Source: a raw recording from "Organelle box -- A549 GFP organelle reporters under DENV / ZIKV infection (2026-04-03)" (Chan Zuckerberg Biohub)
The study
Live A549 human lung adenocarcinoma cells, each well carrying one of six GFP-tagged organelle markers, were imaged in 3D on a spinning-disk confocal in two uninfected wells, a dengue-virus well and a Zika-virus well.

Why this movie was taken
It is one of many fields in a systematic collection, not chosen for what it shows, and may be uneventful. This is an uninfected control, well B6. Left: GFP-tagged MAP1LC3B, a marker for autophagosomes, as a maximum projection that may not span the cells' whole depth, with gamma 0.7; the brightest parts can saturate. Right: label-free phase of the same field, one plane, reconstructed from brightfield. The two panels therefore need not show the same depth. There are only 4 frames, at 0, 6, 12 and 18 h after the first; cells can move, divide or detach unseen between them. Scale 0.352 µm per pixel. Contrast is fixed; bleaching, drift and focus are not corrected. Nuclei and membranes have no channel of their own here.

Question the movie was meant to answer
Without virus, how are the GFP-MAP1LC3B signal and the cells' number, shape and position distributed in this field, and do they change over 18 h, as a comparison for the infected wells?

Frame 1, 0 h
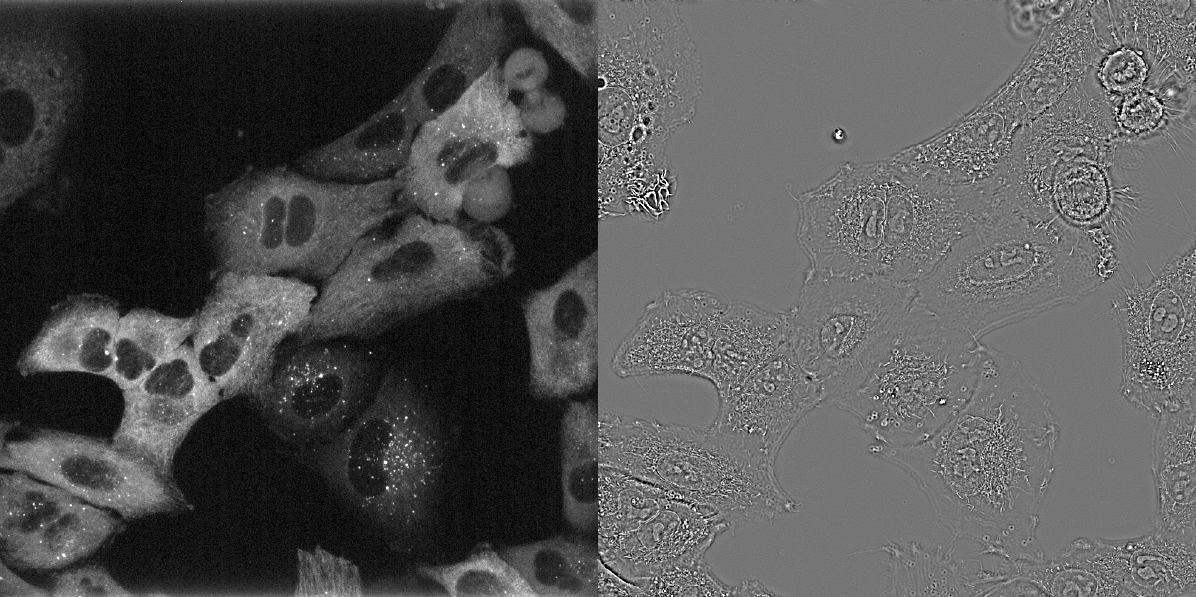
These A549 lung carcinoma cells carry GFP-MAP1LC3B, which reports on autophagy, the pathway that encloses cytoplasm in double membranes and delivers it to lysosomes. From other work, soluble LC3B fills the cytosol until it is joined to phosphatidylethanolamine on growing autophagosomes, where it appears as puncta; lysosomal acid then quenches GFP. Puncta therefore reflect the balance of formation and clearance, not flux. This uninfected well asks how much that balance, and the cells themselves, vary over 18 h without virus.

Most cells now keep LC3B largely soluble, with diffuse cytosolic signal, darker nuclei and only scattered puncta, consistent with low basal autophagy. Two neighbours below the central cluster differ: their cytosol is dim and many puncta crowd around the nucleus. They may have more LC3B on membranes, or slower clearance, though low expression also makes puncta stand out and some could be aggregates.

The cells are mostly flat and spread in loose, contacting groups over about two thirds of the substrate. One pair of nuclei lies closely apposed with no clear edge between them, so they belong either to one binucleate cell or to two daughters still pressed together; other nuclei are lobed. Near the upper group, three cells are rounded, with fine retraction fibres around them. Two touch and are smaller, about 16 µm across against 19 µm for the third, as expected of a pair finishing division beside a cell still in mitosis. Detachment is less likely, but one frame cannot exclude it.

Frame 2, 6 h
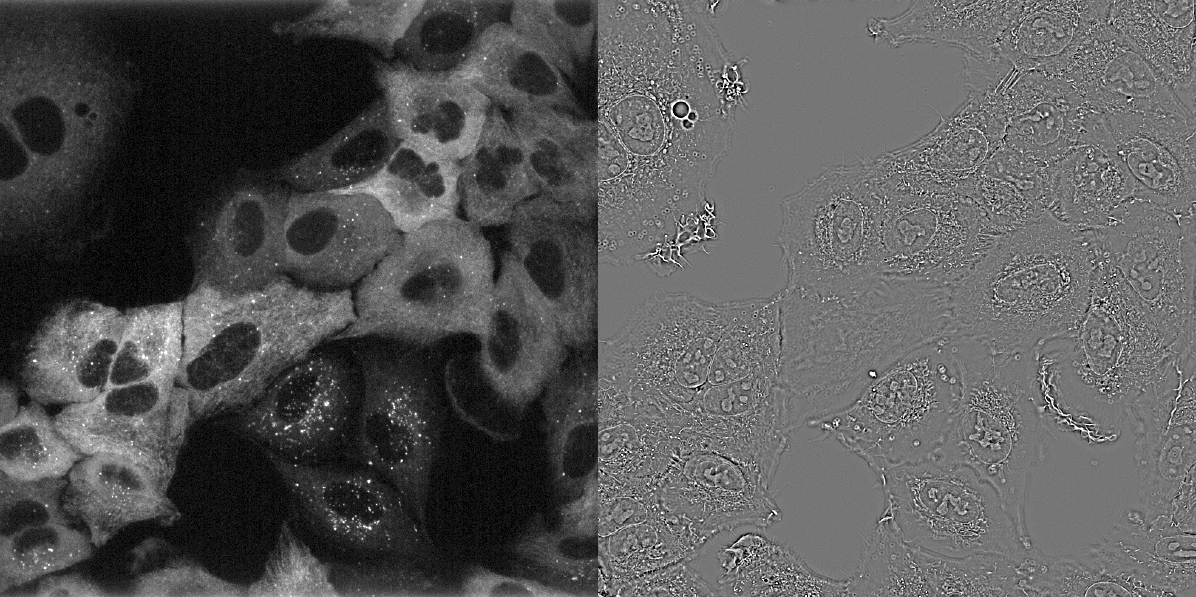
The culture is growing and spreading rather than losing cells, as expected of uninfected A549. The three rounded cells by the upper group are gone, and flat cells, several with lobed nuclei, now occupy that area. This favours mitotic rounding over detachment, although no division was caught. The single bright cell there has been replaced by two equally bright neighbours, probably its daughters. The two apposed nuclei now sit in separate cells with an edge between them, so they probably belonged to daughters that had not yet moved apart.

The dim, punctate cells have gone from two to three. The two that replace the larger one each have a smaller nucleus and a share of crowded perinuclear puncta, which suggests that it divided, although migration is possible. Adjoining cells stay mostly diffuse, so this LC3B pattern looks like a persistent, perhaps inherited, cell state rather than a well-wide autophagic response. The diffuse population is not fixed either: two adjoining bright cells in the central cluster carry about twice the density of bright puncta, while the cell beside them does not change, so focus alone is an unlikely cause. Cells have also closed much of the open substrate toward the right, and one extends a curved, ruffled edge into the remaining gap.

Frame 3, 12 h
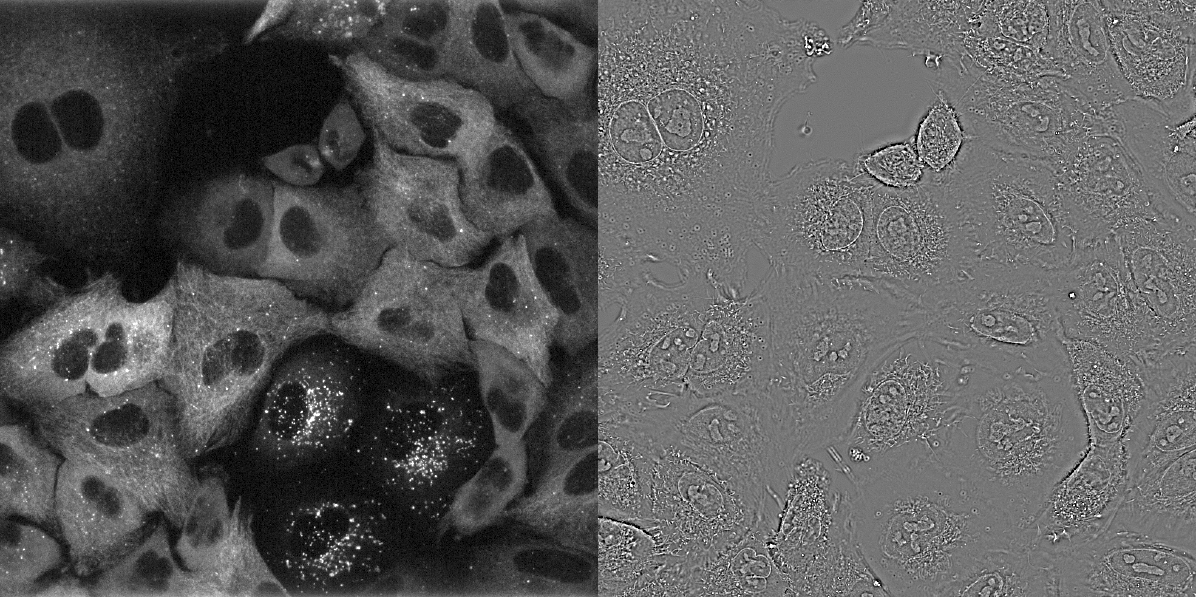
The punctate minority changes most in this interval. The three dim cells stay attached and well spread, and their distinct puncta roughly double, from about 140 to 280 in total, while a bright diffuse pair and its neighbour in the central cluster rise by only about a tenth. LC3B is therefore accumulating on membranes, or being cleared more slowly, in these cells in particular, although aggregates remain possible. In the two farther from the central cluster the cytosol also darkens, perhaps because soluble reporter moves onto membranes or because the cells spread thinner; in the third it hardly changes. Neighbours stay mostly diffuse, again arguing against a well-wide response. Some show fine cytosolic streaks, perhaps LC3B along microtubules, which it can bind, or cytosol displaced by actin bundles.

The uninfected cells keep growing toward confluence, narrowing the upper gap and filling most of the lower one. Two small, compact cells now lie side by side where one elongated cell was. Each has a small nucleus with a brighter LC3B patch on the side facing its partner, a mirrored arrangement that favours recent division. Two narrow cells joined at a thin neck occupy the place of the cell with the ruffled edge and are probably daughters too, though migration could explain them. The very large, flat cell at the edge of the upper gap holds two touching nuclei with no visible boundary between them, so it is probably binucleate.

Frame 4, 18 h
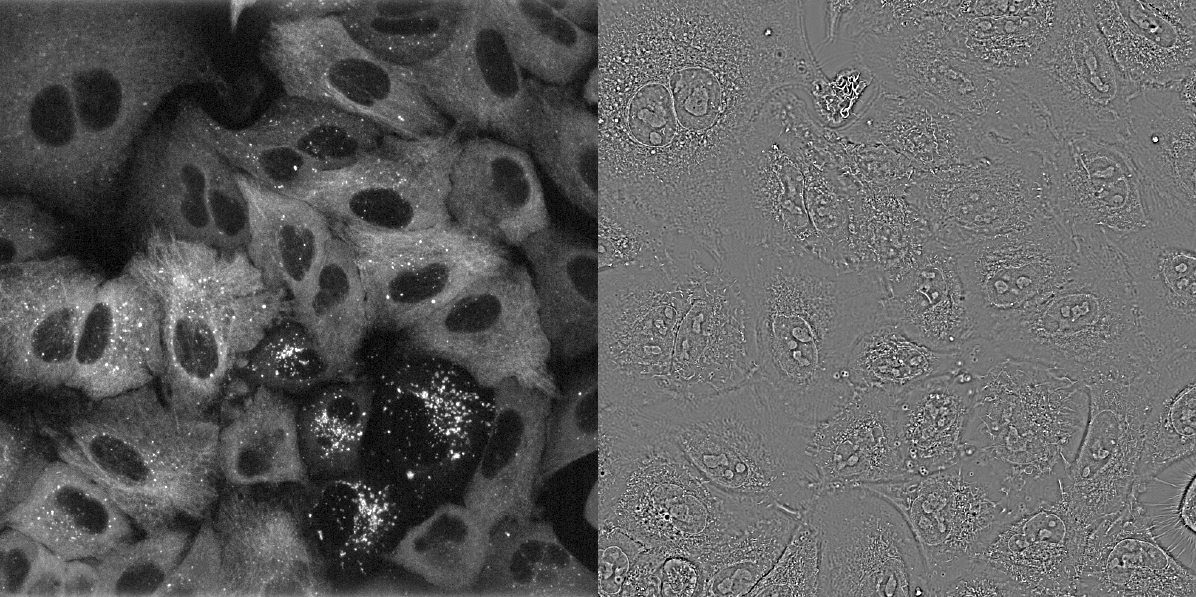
The uninfected culture is still growing, now covering more than nine tenths of the field, and the punctate LC3B minority numbers four cells, apparently by division rather than by recruiting neighbours. Where one dim cell sat beside the central group, two smaller dim cells now lie close together, each with crowded puncta. Each carries roughly 35 to 40 distinct puncta against about 94 in the single cell before, as if the load had been divided between daughters. This supports an inherited state, though the division fell between frames. Across the four cells the puncta total no longer rises. The puncta still bunch mostly to one side of the nucleus, with some short rods. Autophagosomes may be gathering near the centrosome, but GFP aggregates remain possible.

The diffuse cell next to the bright central pair gains brighter puncta, while the pair itself keeps about the same number as before. Crowding or nutrient depletion could be raising basal autophagy modestly in some cells, although a change this uneven does not point to a common response, and focus could contribute.

Cells now fill much of the upper gap. The two compact cells there have probably flattened into it, as daughters do after mitosis. At the right edge, a rounded cell with radial retraction fibres is probably in mitosis. The large cell still holds its paired nuclei, strengthening the binucleate reading.

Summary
In these uninfected A549 cells, GFP-LC3B has two pools: soluble reporter in the cytosol and puncta, which are probably mostly autophagosomes. Puncta number reflects formation minus clearance, so it cannot give flux. Most cells stayed diffuse with relatively sparse puncta throughout, consistent with low basal autophagy. A few cells behaved differently: dim cytosol and crowded perinuclear puncta marked two at 0 h, three at 6 and 12 h, and four at 18 h, probably mainly through division. Their distinct puncta rose from about 90 to 140 to 280 in total by 12 h and then stopped rising. Cytosol darkened in only part of this group, while the nearby diffuse cells kept their signal, so bleaching alone cannot explain the change. Some diffuse cells also gained brighter puncta, one pair already by 6 h and its neighbour by 18 h.

Meanwhile the population grew and spread. Three rounded cells at 0 h gave way to flat cells by 6 h, two compact cells appeared at 12 h and had probably flattened by 18 h, and open substrate largely closed. No division was caught, so lineages are inferred.

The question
The movie answers partly. All four frames show that, without virus, LC3B is mainly diffuse and cytosolic, with a persistent punctate minority. Comparing 0 with 18 h, cells rise by rough count from about 25 to at least 36, including partial cells, and cover goes from about two thirds to more than nine tenths of the field; they become more crowded, with no obvious widespread loss. LC3B is therefore not constant: the minority gains puncta up to 12 h and holds them at 18 h, and modest, uneven gains appear elsewhere. A field from the other uninfected well also develops a cluster of dim, punctate cells by 12 and 18 h, and such cells are present at 0 h in a dengue field and a Zika field. Bright puncta or crowding alone would not indicate infection. Few fields, 6 h gaps, undefined projected depth, possible saturation and uncorrected focus prevent estimates of well-wide variation or autophagic flux.

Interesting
1. The punctate state may be inherited. Dim, punctate cells persist as neighbours for 18 h, their number rises, and the two small ones at 18 h each carry somewhat under half the puncta of the cell they replace. They could share high LC3B lipidation, poor lysosomal clearance, low expression or aggregated reporter. Persistence is clear, but inheritance is only moderately supported. Track lineages every 10 minutes, then use bafilomycin, a lipidation-deficient LC3B mutant and lysosome staining.

2. LC3B is depleted from nuclei in nearly all cells, even in projection, mostly to well under half the cytosolic signal. This is the reverse of COS-7 and HeLa cells, where soluble EGFP-LC3 is enriched in the nucleus and neither blocking export nor starvation changes that much (PMC2843706); in silkworm, Atg8 is nuclear when fed and exported when autophagy is induced (PMC8166822). Retention in cytosolic complexes, active export or a tag effect could explain it here. The depletion is clear; the cause is unknown. Compare endogenous LC3B and untagged GFP in the same cells, with leptomycin B to test export.

3. Lobed nuclei occupy the former rounded-cell area at 6 h, while most nuclei there look smoother by 18 h. They may be newly re-formed after mitosis. However, lobed nuclei also sit in the central cluster at 0 and 12 h and elsewhere at 18 h, so irregular nuclei may simply be common in this line. My confidence is low. Image histone- and lamin-labelled nuclei through division.

